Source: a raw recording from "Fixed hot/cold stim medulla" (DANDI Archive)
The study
The authors image neurons of the medulla (hindbrain) in live larval zebrafish by two-photon microscopy while the water flowing past is warmed and cooled, to ask how hot and cold are represented.

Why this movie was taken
It is one of many planes recorded one after another, each during its own run of the same temperature sequence; it was not chosen for its content and may be uneventful. Fish 85, 6 days post fertilisation, nac -/-; Elavl3-H2B:GCaMP6s, plane index 1; neighbouring regions may be in the field. The calcium indicator is in neuronal nuclei: each small spot is a nucleus, brighter when its neuron is active. One grey panel, 171 frames, each a 6.3 s average, so fast events are blurred; 0-1068 s; 0.893 µm per pixel; fixed contrast, gamma 0.75; light smoothing. Motion and bleaching are uncorrected, the focal plane may drift, fine speckle is photon noise, and the picture may be rotated or mirrored. Approximate temperatures (°C): 24.8 at 0 s, 18.6 at 77 s, 25.3 at 102 s, 24.1 at 135 s, 31.0 at 162 s, 28.8 at 194 s, 34.3 at 224 s, about 32.4 during 250-320 s, 18.2 during 414-498 s, 25.2 during 541-623 s, 32.2 during 665-733 s, 25.4 at 807 s, 18.0 during 923-970 s, 29.3 during 1009-1024 s, 25.4 at 1051 s, 29.7 at 1068 s.

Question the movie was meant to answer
Does the brightness of nuclei in this plane change with water temperature or its direction of change, and if so, which nuclei, where and when?

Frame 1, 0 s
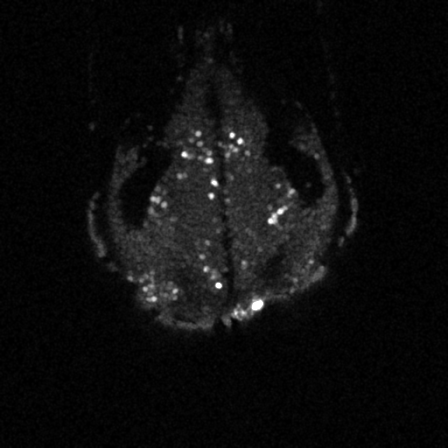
This is the hindbrain of a living larval zebrafish, in which neurons carry GCaMP6s in their nuclei, so calcium that enters during spiking and spreads to the nucleus brightens each spot over seconds. The tissue straddles a dark midline and tapers at one end, probably toward the spinal cord. The dark cavities on either side are probably the ears, which would place the wide end toward the head.

In zebrafish, heat is known to act on trigeminal neurons through TRPV1 from about 28 °C, while the molecular sensor for cold is less clear; larvae avoid water more than about 3 °C above or 4 °C below their 28.5 °C rearing temperature [PMC4294643]. Hindbrain neurons are expected to turn such inputs into signals for temperature or its rate of change that can guide swimming. Warming and cooling the water tests whether neurons here do this, and whether they fire steadily or only during transitions.

At 24.8 °C, before the first cooling, most of the tissue is dim. A minority of nuclei shine: a group on both sides of the midline near the tapering end, a short lateral chain on one side, a row beside the midline toward the wide end, and clusters at the wide margin, one intensely bright. They may be spontaneously active, or may simply hold more indicator; one frame cannot separate these, nor show any temperature tuning.

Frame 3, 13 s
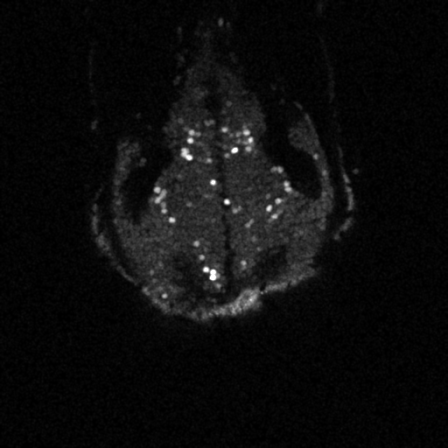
The plane is probably passing into a slightly different depth of the hindbrain, so most of the change is a swap of which neurons are sampled, not a temperature response. The intensely bright body at the wide margin and the cluster across from it largely vanish by 6 to 13 s, while a textured band of tissue takes over that edge and dark patches on both sides of the midline become clearer. Those patches are probably neuropil, where a nuclear indicator leaves little signal. Tissue outlines do not change this way through firing.

A sparse set of strongly fluorescent neurons is present in the new layer too, now in more matched groups beside both ears and near the tapering end. Beside the midline toward the wide end, two touching nuclei brighten as their neighbour fades. Firing could contribute, but the depth change alone could explain it. Cooling toward 18.6 °C at 77 s may have begun, yet no response can be assigned to it here.

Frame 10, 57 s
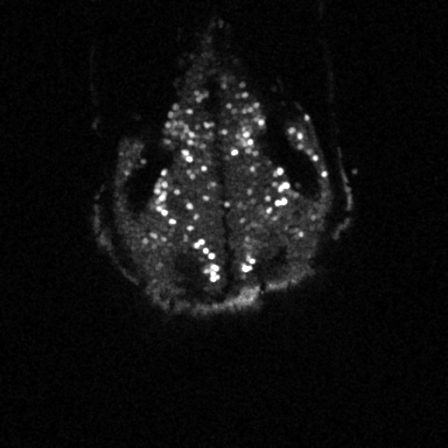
Hindbrain neurons are being recruited in stages, probably as the water cools toward 18.6 °C at 77 s. Apart from the sparse set already bright, including the two touching nuclei of one column beside the midline, nuclei stay quiet to 25 s. A lateral population at the wide end faintly brightens by 38 s, flares at 44 s far more strongly on one side, and largely subsides by 50 s. Columns flanking the midline also fill at 44 s, near 22 °C: the column that held the bright pair gains nuclei, the previously dim one across the midline follows within 6 s, and both stay bright through 57 s. By then nuclei at the tapering end, beside both cavities, and in the tissue outside one cavity have joined.

Tissue outlines shift by only 1-2 µm while new nuclei light up among steady ones, so firing explains this better than depth. The flare could encode the rate of cooling, and the sustained columns accumulated cold or persistent circuit activity; slow nuclear calcium would also prolong the signal. Swimming or arousal triggered by cold, or arising spontaneously, could equally recruit such a broad, bilateral set. Repeated responses in later coolings would separate these. A few midline nuclei dim, so recruitment is not uniform. The neurons outside the cavity might belong to a cranial ganglion.

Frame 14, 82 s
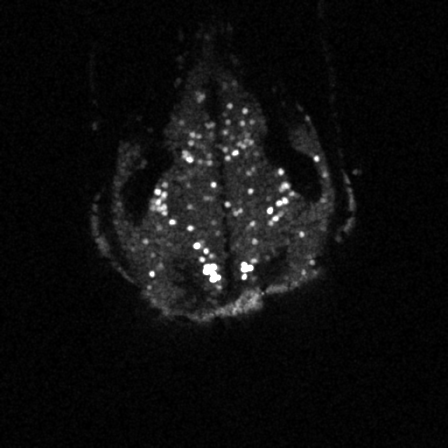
The hindbrain population is splitting into neurons whose activity fades and a smaller set that keeps going. Nuclei at the tapering end and in the tissue outside one ear cavity dim steadily from 57 to 69 s, while the water is probably still cooling toward its 77 s minimum. They are therefore not simply tracking cold; a brief burst, tied to the cooling rate or to swimming or arousal, followed by slow clearance of nuclear calcium, fits better.

The paramedian clusters at the wide end instead stay bright, and the larger one adds nuclei by 69 s, consistent with a sustained cold signal or persistent premotor or state-related activity. A midline nucleus and a lateral one brighten at 63 s and weaken by 82 s.

At 82 s, just after rewarming should have begun, several wide-margin nuclei are newly bright, one of them visible from 75 s. They could be warming-responsive, but nuclei elsewhere also change pattern and the tissue edges shift slightly, so a small depth change may contribute. The clusters' behaviour during rewarming will test the cold interpretation.

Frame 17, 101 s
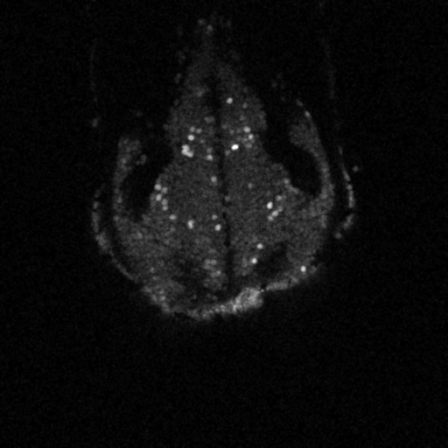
The paramedian clusters at the wide end are shutting down as the water rewarms from 18.6 to about 25 °C. They are still intensely bright at 88 s, drop sharply by 94 s and at 101 s have only about a third of their former signal. Their nuclei remain dimly visible in place while tissue outlines move only 3-4 µm, so falling calcium explains this better than a depth change. Firing probably dropped around 82-90 s, at about 20-22 °C, with slow nuclear clearance trailing behind. This strengthens the sustained-cold reading, although inhibition by warming or the end of a cold-triggered motor or arousal state would look the same. Nuclei beside both ears fade too, more gradually, and keep residual signal.

A few neurons do the opposite. A single nucleus at one wide margin brightens from 82 s, peaks at 88-94 s and fades by 107 s, as a warming-rate signal might. A small group at the other margin also brightens at 88-94 s, but similar spots glowed there at 0-6 s, before any warming, so it is a weaker candidate. Two nuclei beside the smaller cluster and one near the midline are brightest at 94-101 s, perhaps responding later. One margin nucleus suggested earlier as warming-responsive fades through rewarming, which argues against that reading. Repeat warmings must test these few cells.

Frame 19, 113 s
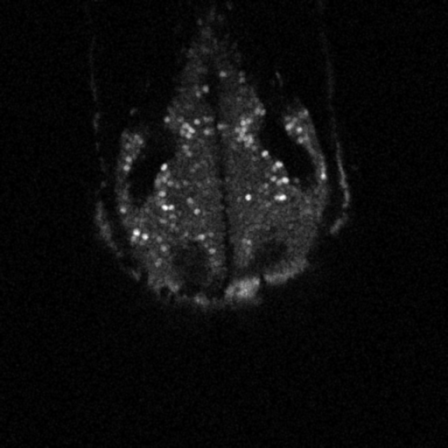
The hindbrain settles briefly, then many neurons light up as the brain itself shifts. From 101 to 107 s, with outlines steady, the two nuclei near the smaller wide-end cluster, several near the midline and the lone margin nucleus all dim. Warming ends near 102 s, so this fits neurons driven by the temperature rise and not by 25 °C itself, though the end of any brief burst would look alike. A small group toward the tapering end brightens slightly instead.

By 113 s many nuclei shine beside both ears and in the tissue outside them, and two strong ones appear at one lateral margin. The wide edge has retracted, part of its bright band is gone and the neuropil patches have changed shape, so different cells are being sampled. The larva probably moved, perhaps in a swim or struggle that also recruited neurons. Temperature is changing little here, so this is poor evidence for thermal tuning. If these nuclei fade while outlines hold, firing contributed.

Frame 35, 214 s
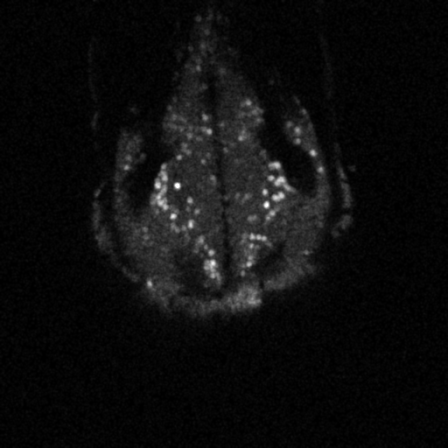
The hindbrain is probably being heated and recruiting lateral neurons, but its depth in the focal plane shifts along with temperature. From 113 to 132 s the outlines hold while the paired margin nuclei and those outside the ears fade, so firing did contribute to that earlier burst. Only a band crossing the midline toward the tapering end stays strong.

Near the 31 °C peak, at 163 s, both ear-side groups are bright as the wide edge shifts. At 176-195 s, during partial cooling, the tissue has slid several micrometres toward the tapering end and the earlier layer returns, looking quiet. One nucleus between the midline and the ear-side group, bright at 113-119 s, flashes at 176 s, nearly vanishes at 182 s and returns at 188-195 s. With the outlines in almost the same place throughout, this is intermittent firing and not a readout of temperature.

From 207 s, heading toward 34 °C, the ear-side groups return and the paramedian clusters at the wide end, faint at 163 s, are bright through 214 s. One nucleus just medial to an ear-side group is bright at 163 s and again from 207 s, so it is a possible heat cell, though the layer changed in between. If the paramedian nuclei are the cells active during cooling, a purely cold-specific signal is unlikely; stronger heat, arousal or motor drive could recruit them, though depth could still contribute.

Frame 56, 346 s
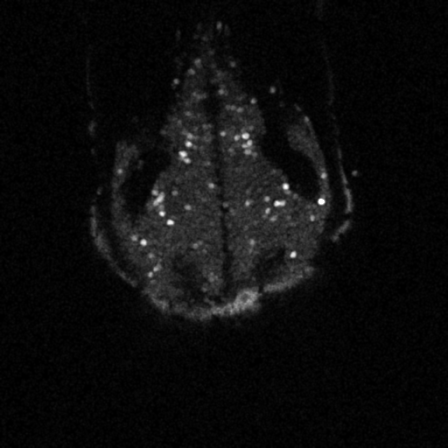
Strong heat engages the paramedian neurons at the wide end in short, repeated bursts and not as a steady code for warmth. The larger cluster is bright to 220 s, dims at 226 s, flares again at 239-251 s, is faint at 258 s, flashes intensely at 270 s and is dark by 276 s, with weaker returns at 289-295 s and at 339 s as cooling begins. The tissue moves less than 1 µm around the 270 s and 339 s flashes, so these are firing; the gain at 245 s coincides with a shift of about 3 µm and is less certain. Water near 32 °C throughout the middle of this series points to an intermittent motor or arousal drive.

The ear-side groups weaken toward 283 s, brighten on both sides at 295-302 s, then weaken by 327 s. The brain jolts at 289-295 s, so a swim may have recruited them. The nucleus just medial to one ear-side group behaves differently, staying bright from 207 to 270 s and returning at 283-289 s, a candidate for heat. One nucleus outside an ear rises from 258 s and is bright for most of the time since, through plateau and early cooling.

By 333-346 s, early in the cooling toward 18 °C, scattered lateral nuclei at the wide end light up on both sides, more on one, and paired groups toward the tapering end brighten, while outlines barely change from 327 s. One of these lateral nuclei also flared at 44-57 s in the first cooling, making it a candidate cooling-rate neuron.

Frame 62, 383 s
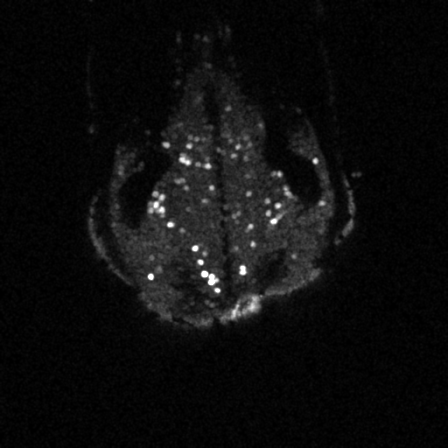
The paramedian neurons at the wide end are firing again as the water cools from 32 toward 18 °C, but the two sides are not locked together at first. A touching pair on one side flares at 364 s, near 26 °C, dims by 377 s and flares again at 383 s, near 23 °C. The chain across the midline is silent at 364-371 s, appears at 377 s and is intensely bright at 383 s, so the strong state begins on both sides together. Outlines barely move in those last seconds, so firing is the best explanation. The return during a second cooling, again at about 22-23 °C, supports cold drive, but the stuttering, one-sided prelude does not follow a smooth temperature ramp. It suggests turning or other premotor circuits engaged by cold; the earlier bursts in heat also fit this.

The lateral nuclei bright from 346 s mostly fade by 364-371 s while one margin neighbour strengthens and persists, so the group is not uniform. The tissue slides slowly by about 4 µm from 346 to 383 s, so depth may contribute to these changes and to the fuller ear-side groups.

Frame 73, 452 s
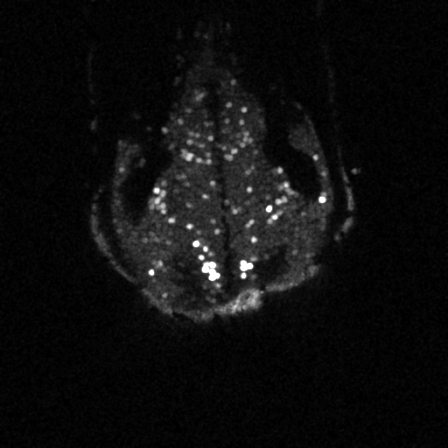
The paramedian neurons at the wide end hold their activity into the cold plateau and recruit neighbours, as a sustained cold signal would. Both clusters stay intensely bright from 383 s through arrival at 18 °C near 414 s and on to 452 s. The larger one gains nuclei from 408 s, while the opposite pair grows to about four by 427-440 s. Nuclear calcium cleared by two thirds within about 13 s in the first rewarming, so firing is probably continuing after the temperature stops falling. Cold could also raise calcium directly: cooling larvae to about 11 °C lifted nuclear calcium broadly in other work [PMC8996001]. Here selected nuclei stand out over dim neighbours, which favours a circuit signal. A cold-driven motor or arousal state remains possible, given their earlier bursts in heat.

Other neurons behave more transiently. The ear-side groups and the paired nuclei toward the tapering end are fullest around 415-427 s, then weaken by 452 s, suggesting adaptation to steady cold. A few lateral nuclei flash mainly at 427 s. The nucleus outside one ear, bright at 258-371 s and weaker at 377-433 s, returns at 440-452 s as the tissue slides back about 4 µm; it was active in warm water too, so refocusing explains this better than a slow response to cold. Rewarming after 498 s will test whether the clusters shut off again.

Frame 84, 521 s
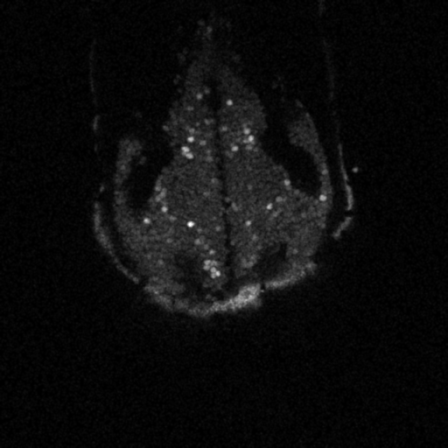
The paramedian neurons keep firing through the whole cold plateau and shut off once rewarming begins, repeating what they did in the first cold episode. Both wide-end clusters stay intensely bright from 452 to 503 s, and the chain running from each toward the ear gains or strengthens nuclei by 477-496 s. The smaller cluster falls first, by 515 s; by 521 s, near 22 °C, the larger cluster is dim but still in place and the opposite one has nearly vanished. Outlines barely change from 509 s, so falling calcium is the best explanation. The repeated shutoff strengthens a sustained cold signal, or a cold-maintained motor state, over chance timing, but their bursts during heat still argue against pure cold tuning.

The ear-side and tapering-end groups also hold residual activity to about 496-509 s before dropping, so the adaptation suggested earlier is only partial. The bright nucleus outside one ear dims at 496-509 s, flashes again at 515 s and is gone by 528 s, so its activity does not follow the rewarming in a simple way. At 521 s one chain nucleus outlasts its neighbours, and a lateral nucleus newly brightens, a tentative warming candidate.

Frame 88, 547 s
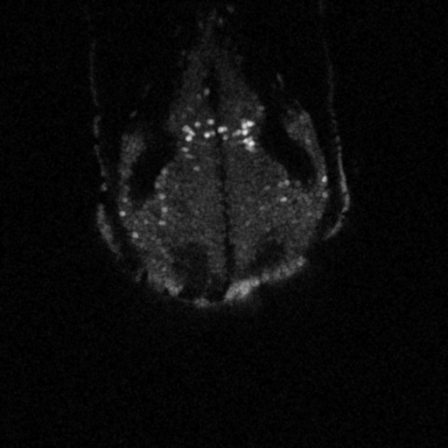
The hindbrain finishes shutting down its cold-associated activity as the water climbs to about 25 °C. The remaining paramedian cluster nearly disappears by 528 s while the tissue outlines hold, so falling calcium explains the loss. The lone chain nucleus drops at the same time and is gone by 534 s, making its earlier persistence a short lag and not separate tuning.

Beside one ear, a lateral nucleus brightens through 528 s, peaks at 534 s and weakens by 540 s, with a neighbour appearing briefly at 534 s. Peaking during the rise and declining as it ends is what a warming-rate neuron should do, resembling the margin cells of the first rewarming.

Toward the tapering end, a bilateral band spanning the midline builds from 534 s and is intense by 547 s. A similar band persisted near 25 °C after the first rewarming, but the wide edge is thinning and the neuropil patches are enlarging again, so the new depth may bring these neurons into view. If they dim while outlines stay fixed, firing contributed.

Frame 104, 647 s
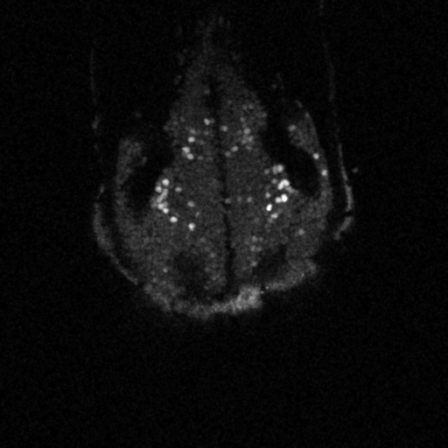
The hindbrain now recruits neurons at the wide end and then beside both ears, probably as the water warms from 25 toward 32 °C. One paramedian cluster and its chain, dark at 603-622 s, brighten modestly at 628-641 s, near 26-28 °C, and fade by 647 s. The outlines hold through 635 s, so this brief start is probably firing, and it occurs in mild, rising temperature. On each side a few ear-side nuclei glow through 597-628 s, but by 647 s they form two dense, strongly bright groups. Similar groups appeared near the 31 °C peak and on the way to 34 °C, so they are repeat candidates for a warming signal. They were also active during cooling and at steady heat, so arousal or motor drive remains plausible. The brain jolts at 641 s, so a swim may have recruited some of these nuclei.

At steady 25 °C, the midline-spanning band toward the tapering end stays bright for about 80 s, with mostly the same nuclei, although the tissue slides by about 9 µm. That argues against a brief rewarming burst and against a pure layer effect, and suggests tonic firing or high indicator content. It weakens by 647 s with the tissue within about 1 µm of its position at 628 s, so damping by warmth is possible, though the neuropil patches have changed and refocusing is not excluded. Scattered nuclei at 565 s and ear-side ones at 578 s change without a temperature step, showing ongoing spontaneous or behaviour-related activity.

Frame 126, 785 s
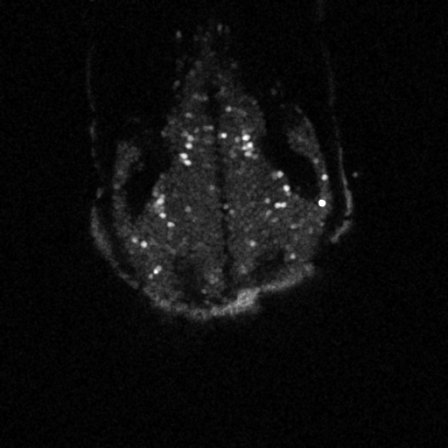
The hindbrain cycles through repeated bursts in steady heat, then shifts toward lateral neurons as cooling sets in. The paramedian clusters at the wide end flicker at 660 s, 685-697 s and 710-716 s in water near 32 °C, flare at 741-748 s just as cooling begins, are dark at 754-766 s and flare once more at 773-779 s, near 28 °C. Outlines barely move around the last two flares, so firing is likely. These bursts are brief and weaker than the response to cold, and they span heat and mild cooling, so an intermittent motor or arousal drive fits better than a temperature code.

The ear-side groups lose nuclei by 672-678 s, when the tissue slides by several micrometres, refill by 716 s and thin again by 785 s, so they do not simply track warmth. The nucleus just medial to one ear-side group, bright in the first heat period, is bright again at 660-672 s, 685-722 s and 735-748 s, but was dark at 25 °C with the tissue in the same position, which makes it the best heat candidate so far.

Other neurons rise as the water cools toward 25 °C: the tapering-end groups, one nucleus outside an ear from 748 s, and lateral wide-end nuclei at 773-785 s, more on one side. Two of these lateral nuclei sit exactly where nuclei brightened early in the previous cooling, and one of them also flared in the first, which strengthens them as cooling-rate candidates.

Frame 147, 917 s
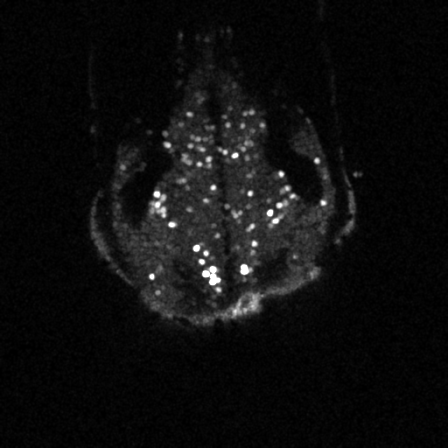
The paramedian neurons at the wide end re-enter their strongly active state as the water begins to cool from 24 toward 18 °C, the third cold episode to recruit them. The smaller pair brightens briefly at 798-810 s, near 25.5 °C, fades by 829 s, and flashes again at 842-854 s while the water drifts near 24.6 °C. The larger cluster across the midline switches on at 867-873 s, at about 24 °C, and stays intense, extending its chain toward the ear by 892-917 s. The pair becomes fully bright only by 892-898 s. Early flashes of the pair also preceded the previous cold state, but the lasting activity again did not start on that side. Tissue outlines at 785 and 873 s lie within 1 µm of each other, yet the cluster is faint in one and brilliant in the other, so firing explains the gain better than depth.

The lateral wide-end nuclei seen at 785 s mostly fade by 804 s and return only modestly at 873-892 s, weakening a simple cooling-rate reading.

By 917 s, ear-side and tapering-end neurons join broadly. The tissue slides by about 2 µm after 892 s, but a similar layer at 829 s was much quieter, which favours cold or arousal-driven firing.

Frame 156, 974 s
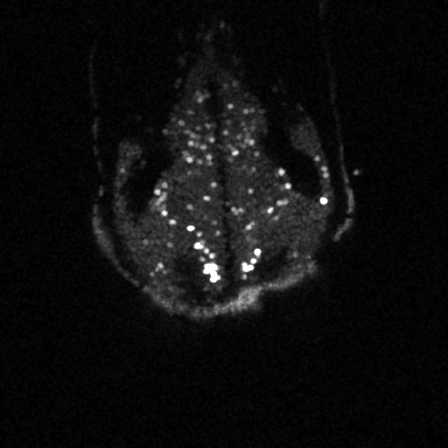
The paramedian neurons at the wide end sustain their firing through the 18 °C plateau and recruit more of their chains, as in the previous cold episode. The larger cluster stays intense throughout. The opposite pair gains neighbours by 930-936 s, then nuclei running toward the ear by 955-967 s. The early gains come while outlines hold, so they probably reflect firing; the later ones coincide with a small depth shift after 955 s, when the wide edge changes.

Other neurons follow a different course. Two lateral wide-end nuclei appear at 930-936 s, around arrival at 18 °C, and fade by 955 s, a brief response that could mark the end of cooling or spontaneous activity. The ear-side groups stay full to about 955 s, then thin, partly perhaps from refocusing. The nucleus outside one ear, bright at 905-917 s and weak by 942 s, returns at 949-955 s and is brightest at 967-974 s, as the tissue slides back by about 3 µm. At this same spot it was also bright in warm and mild water, so it is not a cell specific to cold.

Rewarming has barely begun, and the clusters show no shutoff yet.

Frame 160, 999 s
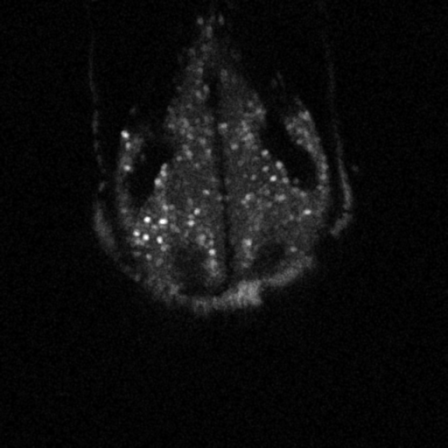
The paramedian neurons at the wide end shut off for the third time as rewarming from 18 toward 29 °C begins. Both clusters are still intense at 980 s, fall at 986 s and are faint by 993 s, near 24 °C, while tissue outlines move only about 2 µm, so falling calcium explains the loss. Three matching shutoffs, at roughly 21-24 °C, make a link to rewarming hard to dismiss, although a cold-maintained motor state would end the same way. The chains and the ear-side groups dim alongside them, as does the nucleus outside one ear, though that cell was also active in warm water.

A few neurons rise during early warming. Three nuclei flanking the midline toward the tapering end, dimming to 980 s, rebound at 986-993 s; they were also bright in cold, so warming is not their only drive. A lateral nucleus beside one ear, dark through the cold, brightens at 993-999 s. It is the same nucleus that peaked at 534 s in the previous rewarming, which makes it the best warming-rate candidate, although it was silent in the first. Two nuclei at one wide margin flash at 980-986 s and fade by 993 s, but they are not the margin nucleus of the first rewarming, and one of them was bright during the first cooling.

By 999 s the brain jumps by about 3 µm and the neuropil patches change shape, so the strong one-sided lateral group probably mixes refocusing with firing.

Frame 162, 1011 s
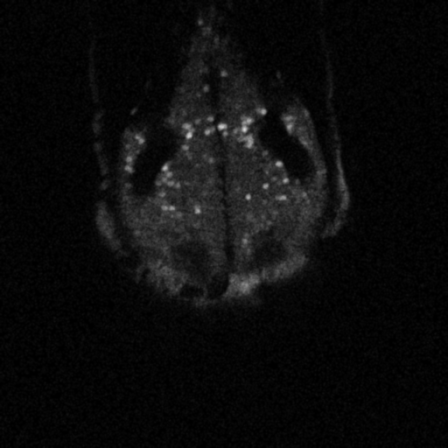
The hindbrain reaches its warm level near 29 °C, but the focal plane moves to another layer as it does, so only part of the turnover can be called firing. The one-sided lateral group, brilliant at 999 s, is faint by 1005 s. Its loss before warming ends could mark a brief rate response, but slow nuclear calcium should leave more signal behind, so refocusing probably helped.

Beside the opposite ear, three or four nuclei and one nearer the midline brighten at 1005 s, while the water is probably still warming. They remain visible but dimmer at 1011 s despite the layer change, making them reasonable warming-rate candidates.

The midline-spanning band toward the tapering end emerges at 1005 s and strengthens by 1011 s, as the wide edge retracts and wide-end nuclei give way to smooth, neuropil-like tissue. This band also followed both earlier rewarmings from cold, to about 25 °C, so it is not tied to that temperature. Its return with similar depth changes suggests that warming may shift the tissue itself, confounding any tuning.

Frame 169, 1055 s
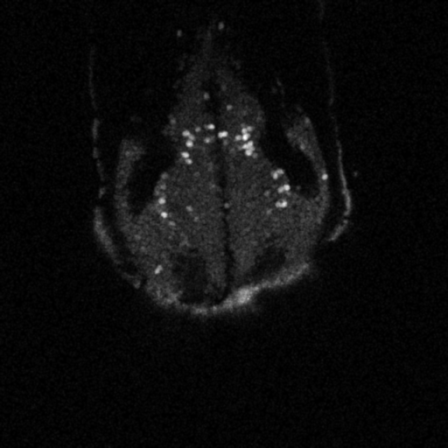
Neurons beside both ears, and one nearer the midline on each side, fire together just after the water reaches about 29 °C. Faint or modest at 1011 s, these nuclei are brilliant at 1018 s. The tissue slid back by about 4 µm in between, so some of the gain is refocusing, but the nuclei also outshine their own level at 1005 s, when the tissue lay in the same position. By 1024 s the two medial ones have fallen sharply while outlines match within 1 µm, so that drop is a real loss of calcium; the ear-side groups weaken more slowly. Such a brief, matched burst at steady temperature fits a delayed response to warming or a swim command better than a code for warmth. The medial nuclei also flashed intermittently earlier, during both warming and partial cooling, which favours the motor reading.

The midline-spanning band strengthens between 1030 and 1049 s, during cooling toward 25 °C. The tissue slides about 4 µm over the same seconds, so depth may explain much of this, but the band's presence shows that warming is not required. It thins by 1055 s, as the slide continues.

A lateral wide-end nucleus, faint at 1043 s, brightens by 1049-1055 s. The slide overlaps this rise, so it is only a weak cooling-rate candidate. The paramedian clusters stay silent throughout, so mild cooling from warmth does not recruit them here.

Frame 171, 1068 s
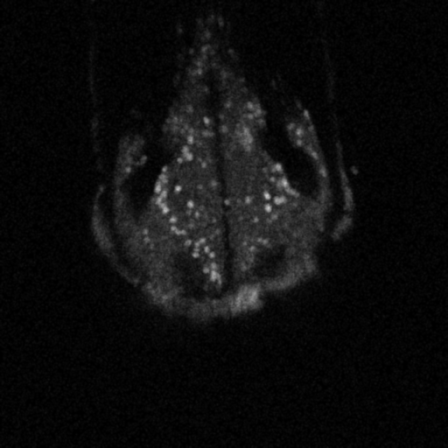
The hindbrain is warming from about 25 toward 30 °C, and a broad set of neurons appears as the brain shifts, perhaps with a swim or struggle. At 1062 s, with outlines nearly steady, two nuclei beside the midline brighten and a few emerge between one ear and the paramedian cluster, tentative warming candidates. The lateral wide-end nucleus fades, as a cooling-rate neuron might.

By 1068 s one paramedian cluster and its chain toward the ear are bright, the other side is only faint, and nuclei appear beside and outside the ears and toward the tapering end. The midline-spanning band is replaced and the wide edge thickens, so refocusing explains much of this. Some firing is still likely, because this chain was dim in similar layers. This brief appearance resembles the earlier bursts in warm water, including the one at 628-641 s on the way up from 25 °C. Across the movie, the sustained paramedian activity below about 22-24 °C and its shutoff on each rewarming from cold are the most repeatable thermal effects; the brief bursts in warmth point to an added motor or arousal drive, which remains unresolved.

